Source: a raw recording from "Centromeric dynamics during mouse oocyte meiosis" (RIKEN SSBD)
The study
Confocal time-lapses of mouse oocytes in meiosis, following SUMO, PIAS ligases, Sgo2 and PP2A at centromeres, and centromeric cohesion.

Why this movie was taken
It is one of several recordings in a set on the localization of the PIAS proteins (PIAS1 to PIAS4), each expressed as an mEGFP fusion; this one is PIAS1. No other treatment or genotype is stated. Left panel: fluorescence, a maximum projection of 17 planes 1.5 µm apart, so depth is lost and overlapping signals may lie at different heights. Green is mEGFP-PIAS1; magenta is not named and is probably H2B-mCherry (chromosomes). Right panel: transmitted light, middle plane only. 0.128 µm per pixel, a field of 33 µm per panel. 218 frames, about 3.01 min apart, 0 to 653 min; the meiotic stage at time 0 is not recorded. 120 frames are missing and black. Whole-field jumps are probably the microscope re-centring. Images are smoothed, gamma 0.8, with fixed contrast per channel; bleaching is uncorrected, so slow dimming is hard to interpret. The recording was not selected for what it shows.

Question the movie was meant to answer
Where is mEGFP-PIAS1 in the oocyte relative to the chromosomes, and does its distribution change over time?

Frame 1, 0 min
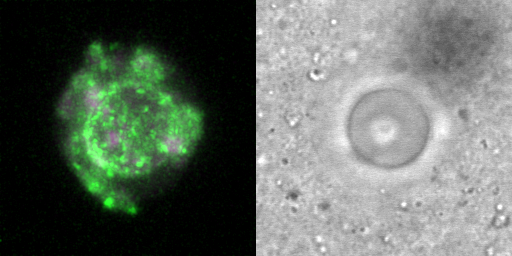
This is a mouse oocyte at the germinal vesicle stage of prophase I, with its large nucleus apparently intact; whether it has already been released from arrest cannot be told from one frame. Transmitted light shows a smooth sphere about 10 µm across, the compact nucleolus typical of this stage, in a clear zone surrounded by granular cytoplasm. When arrest is released, Cdk1 activity normally breaks down the nuclear envelope, the chromosomes condense, and a spindle aligns the bivalents. Separase then cuts arm cohesin at anaphase I, while Sgo2-PP2A protects centromeric cohesin so that sisters stay paired until meiosis II. PIAS proteins are E3 ligases that help attach SUMO to target proteins, so where PIAS1 sits suggests where it could act, though location alone does not show ligase activity.

mEGFP-PIAS1 is concentrated in the nucleus, with little signal in the cytoplasm. It forms many foci and irregular patches over a region about 20 µm wide, including a dense rim that matches the nucleolar outline. Foci appearing inside that outline may lie above or below the nucleolus. The probable H2B signal is dimmer but covers the same territory, including the nucleolar rim, with a few bright knots that are probably compact heterochromatin. PIAS1 is therefore probably on or near chromatin, but its own foci are much finer than the H2B-like pattern, and individual chromosomes and centromeres cannot be identified. The fusion is expressed, so its abundance may exceed normal.

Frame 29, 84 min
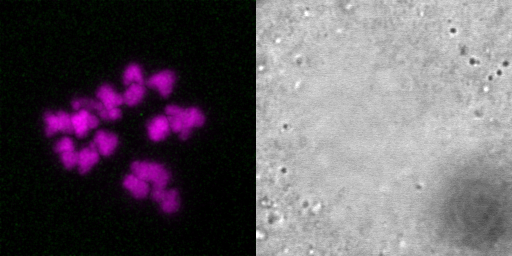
The oocyte has resumed meiosis and reached early prometaphase I. Nuclear envelope breakdown falls between 24 and 30 min: the nucleolus and the nuclear outline are still sharp at 24 min, and by 30 min both are gone, leaving a granule-poor zone where a spindle probably assembles. Breakdown this early suggests that it had already been released from arrest when recording began. The chromosomes condense progressively, from tangled threads at 36 to 42 min to short rods at 57 min and compact, partly two-lobed bodies at 84 min. These are probably bivalents, still scattered rather than aligned.

mEGFP-PIAS1 leaves the nucleus in about 20 min. Its nuclear signal holds until 15 min, falls by about a quarter by 24 min while the outline is still visible, drops to about a quarter of its 15-min level at 30 min, when a diffuse remnant still coats the condensing chromatin, and reaches background by 42 min. The probable H2B signal keeps its total over the same minutes, so neither bleaching nor a focus change explains this. PIAS1 probably detached from its nuclear sites, perhaps under Cdk1-driven phosphorylation, and was diluted into the much larger cytoplasm, though degradation is possible. The early part of the loss suggests that release, or leakage through a weakening envelope, begins before the nucleus visibly opens.

No chromosomal or centromeric foci are seen at 84 min, although a weak centromeric pool could remain below detection. Brighter probable H2B fits compaction.

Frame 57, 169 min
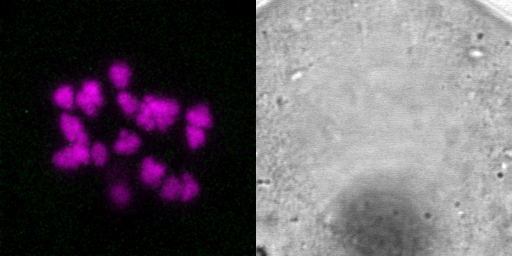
The bivalents are still in prometaphase I, moving but not aligned, roughly two hours or more after nuclear envelope breakdown. The clumps seen at 84 min open up: by 126 min the bivalents lie loosely around an open centre, and by 153 min some appear within it, though in projection these could lie above or below. Their spread stays about 20 µm wide, with no plate and no separation into two sets.

In other mouse oocytes, microtubules carry bivalents outward into a belt around the young spindle before stable attachment and congression. The arrangement at 126 min fits this but does not prove it. The spindle is unlabelled, though the granule-poor zone persists. The cortex comes into view, but re-centring or oocyte rotation could explain this as well as movement of the chromosomes toward it.

mEGFP-PIAS1 shows no detectable return to chromosomes or presumed centromeres. Isolated specks change position and do not track bivalents, so they are probably noise. The loss after envelope breakdown is therefore sustained, within detection limits.

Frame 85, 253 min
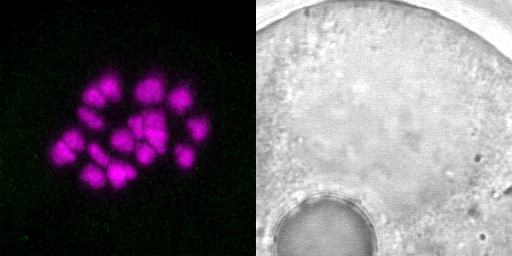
The bivalents remain paired and are probably nearing or in metaphase I, about 3.5 to 4 hours after nuclear envelope breakdown. The oval they form keeps its length of about 20 µm, but its short axis narrows from roughly 19 to 15 µm. Bodies occupy both its centre and rim, and the dim bodies of 169 min give way to more uniform H2B-like signal. This would fit a plate seen face-on, with most bivalents at similar depth, so the lack of a line does not exclude alignment. Incomplete congression fits too. Neighbours still regroup, as microtubule pulling would cause, but no two sets separate, so anaphase has not visibly begun.

mEGFP-PIAS1 still makes no detectable chromosomal or centromeric foci. A very faint haze now ends near the cortex, consistent with dilution into cytoplasm, though autofluorescence is possible.

The smooth 13-µm sphere beside the spindle region is probably an injected oil droplet, not a re-formed nucleolus, because the bivalents remain condensed.

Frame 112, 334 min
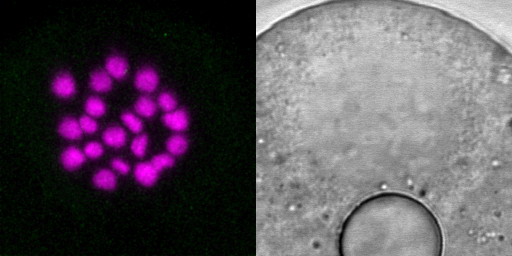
The oocyte is now probably in metaphase I, about five hours after nuclear envelope breakdown, with its bivalents in a plate seen nearly face-on. Crowded groups are still present at 280 min, loosen by 295 to 307 min, and by 334 min about 20 mostly separate bodies can be counted, matching the 20 bivalents expected in a mouse oocyte. Their oval outline becomes a disc about 18 µm across, and most bodies look round, as bivalents would if stretched between opposite poles and viewed end-on. This strengthens the face-on reading at 253 min. Spindle rotation toward this view could contribute to the change, along with bivalents settling into biorientation; without depth, full alignment remains unproven.

The count argues for intact bivalents, although two sets separating straight along the viewing axis could overlap in projection.

mEGFP-PIAS1 still shows no consistent chromosomal or centromeric foci; rare specks at single bivalents do not persist and are probably noise.

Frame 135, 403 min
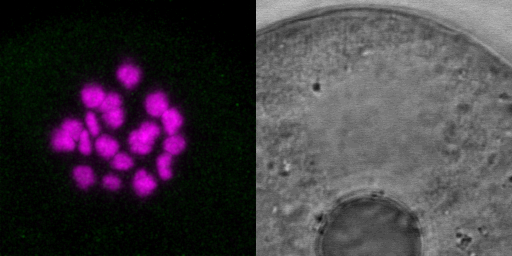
The oocyte probably remains in metaphase I, about six hours after nuclear envelope breakdown, with its bivalents still joined. About 19 bodies can be made out, a few overlapping, within the same disc of about 18 µm. This gives no sign that separase has cut arm cohesin, though separation along the viewing axis would be hard to see. In other mouse oocytes anaphase I often comes later than this, so the wait need not mean an arrest.

Within the disc, the bivalents regroup: some neighbours now touch or overlap, one sits apart at the edge nearest the cortex, and several look elongated. Microtubule pulling and small changes in spindle tilt would both do this. The granule-poor spindle zone persists, and the oil droplet's altered look is probably a focus shift.

mEGFP-PIAS1 forms no chromosomal or presumed centromeric foci. Its faint haze is no stronger among the bivalents than in the surrounding cytoplasm, which argues against a sizeable spindle pool.

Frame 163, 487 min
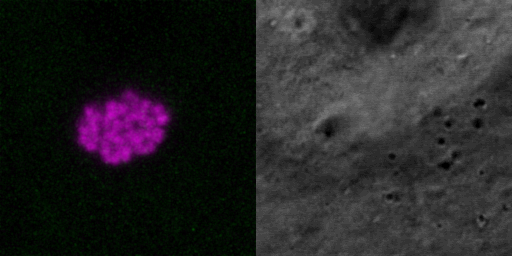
The oocyte goes through anaphase I at about 430 min, close to seven hours after nuclear envelope breakdown. The bivalents are still whole at 421 min, their lobes begin to part at 427 min, and at 433 min at least 25 smaller, mostly two-lobed bodies can be counted in the part of the group still in view. That is more than 20 bivalents could supply, so separase has probably cut arm cohesin and these are dyads of two sets, overlapping because the spindle points along the viewing axis. At the same moment a rounded bulge about 17 µm wide stands out from the cortex next to the spindle, probably the first polar body being pushed out.

By 439 min only one set, about 15 resolvable bodies, remains in view over about 14 by 12 µm. The other has probably been carried out of the imaged depth toward the opposite pole, and which set is followed cannot be told from these frames. The remaining dyads then draw together, touching in chains at 445 min and packing by 464 to 487 min into one mass about 12 by 10 µm, as dyads do when pulled to a pole at the end of anaphase. The view through transmitted light changes as the field follows the chromosomes to a new depth.

mEGFP-PIAS1 shows no consistent foci on the chromosomes through the split or up to 487 min, so homologue separation does not by itself bring it back at once.

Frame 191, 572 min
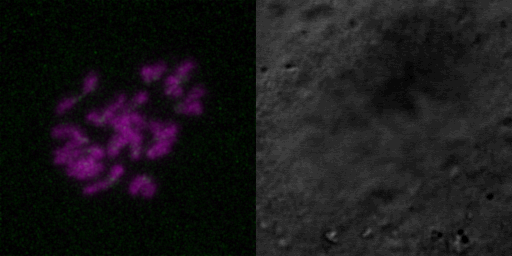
MEGFP-PIAS1 returns to the chromosomes about an hour after anaphase I, while the dyads are still packed together. A few foci appear at 491 min, about a dozen stand out by 500 to 509 min, many along the edge of the mass, and they stay on as the mass opens. The return therefore begins between the two divisions, before the chromosomes visibly loosen. The probable H2B signal falls over these minutes while PIAS1 rises, and the foci do not follow the strongest H2B-like signal, which argues against bleed-through. Dephosphorylation as Cdk1 activity dips after anaphase I could expose binding sites, although nothing here reports it.

The dyads then loosen, probably entering prometaphase II, about nine hours after nuclear envelope breakdown. The oval, about 12 by 9 µm at 509 min, opens from 527 min, with chains of chromosomes beside a denser group at 545 min, and by 572 min rods, V-shaped and crossed bodies scatter over almost 20 µm. Mouse chromosomes have their centromeres near one end, so sisters joined only there can splay into V shapes or end-to-end pairs. This fits dyads that kept centromeric cohesion through anaphase I, and their renewed spreading suggests that this is the set retained in the oocyte.

By 572 min foci lie at some rod ends and on a thin link between two rods, where sister centromeres might sit. PIAS1 is therefore probably rebinding near centromeres, though no marker confirms this.

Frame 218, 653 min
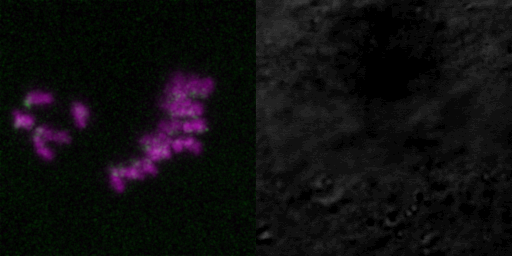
The oocyte is probably in prometaphase II, about ten and a half hours after nuclear envelope breakdown, with most dyads gathered into a plate seen roughly side-on. By 599 min many dyads form a loose column, with others scattered beside it. By 626 min fewer lie between, and by 653 min the column is a bent band about 18 µm long. Congression by microtubule motors would do this, though a turning spindle could sharpen the band. About five dyads remain roughly 8 to 13 µm from the band, probably near a pole and not yet bioriented. A separated anaphase set should be larger and more compact, but mis-segregated chromosomes cannot be excluded. The movie ends before their fate is clear.

mEGFP-PIAS1 keeps accumulating on the chromosomes: its signal there roughly triples between 572 and 653 min, while the H2B-like signal rises by only about a fifth, so improved imaging depth alone cannot explain it. The signal remains far dimmer than it was in the germinal vesicle. Foci recur at rod ends and at the apex of V-shaped dyads, including several in the outlying group, where joined sister centromeres would sit. This strengthens the case for rebinding near centromeres: PIAS1 is nuclear before envelope breakdown, undetectable on the chromosomes through meiosis I, then steadily restored as meiosis II is set up, without a centromere marker to prove the site.

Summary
Meiosis I separates homologous chromosomes, and meiosis II separates the sisters kept together by centromeric cohesin. This mouse oocyte begins with its germinal vesicle intact and mEGFP-PIAS1 concentrated there. The nuclear envelope breaks down between 24 and 30 min. PIAS1 starts to leave shortly before and is gone by 42 min, probably by release and dilution, though degradation is possible. The chromosomes condense into compact bivalents by 84 min and move about without aligning through 169 min. By 334 min about 20 mostly separate bodies form a disc, probably a metaphase I plate seen face-on. Anaphase I follows at about 430 min: at 433 min at least 25 smaller, two-lobed bodies are in view and a bulge, probably the first polar body, stands out from the cortex. One set then packs into an oval by 487 min. Weak PIAS1 foci return to it from 491 min, before the dyads spread again by 572 min, probably in prometaphase II. By 653 min most form a bent band, with about five outside it.

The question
The movie answers this partly. PIAS1's distribution clearly changes. At 0 min it fills much of the nucleus as foci and patches, including a rim around the nucleolus, over the same territory as the probable H2B signal but in a finer pattern. From 42 to 487 min, through metaphase and anaphase I, no consistent chromosomal signal is detectable. Foci appear at 491 min, about an hour after anaphase I, are clear by 500 to 509 min, and roughly triple in strength between 572 and 653 min, at some rod ends and V apices, probably near centromeres. Two sister recordings of PIAS1 oocytes show the same order: loss at envelope breakdown, none or almost none on bivalents, and foci returning after anaphase I. Projection, missing frames and the lack of a centromere marker leave the site unproven, and a weak meiosis I pool could be missed.

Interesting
1. PIAS1 returns after anaphase I but not before, although chromosomes are condensed in both divisions. Altered phosphorylation or exposure of binding sites could explain this. Newly made fusion protein is less likely alone, because the faint cytoplasmic haze grew during meiosis I without any chromosomal foci, though autofluorescence could add to that haze. Better imaging depth is also unlikely, because the H2B-like signal was brighter in meiosis I. In both sister recordings the oocyte's chromosomes gain foci, while those in the polar body show none that are clear. I am confident in the return but unsure of its cause. Centromere labelling, photobleaching recovery and phosphosite mutants would test it.

2. Before envelope breakdown, PIAS1 forms a dense rim around the nucleolus, where the H2B-like signal also forms a rim. It could bind pericentromeric heterochromatin gathered there; in other mouse oocytes with chromatin wrapped around the nucleolus, SUMO is enriched along this heterochromatin rim (PMC9194678). The PIAS1 rim is clear, but its identity is not. Satellite DNA FISH with endogenous PIAS1 and SUMO staining would test this; SUMO-binding and ligase-dead mutants would show what holds it there.

3. About five dyads lie outside the band at 653 min. They could be congressing late or mis-segregated; PIAS1 excess or light damage could contribute. Confidence is low because the movie ends. Longer imaging with spindle and kinetochore labels, and uninjected and low-light controls, would help.

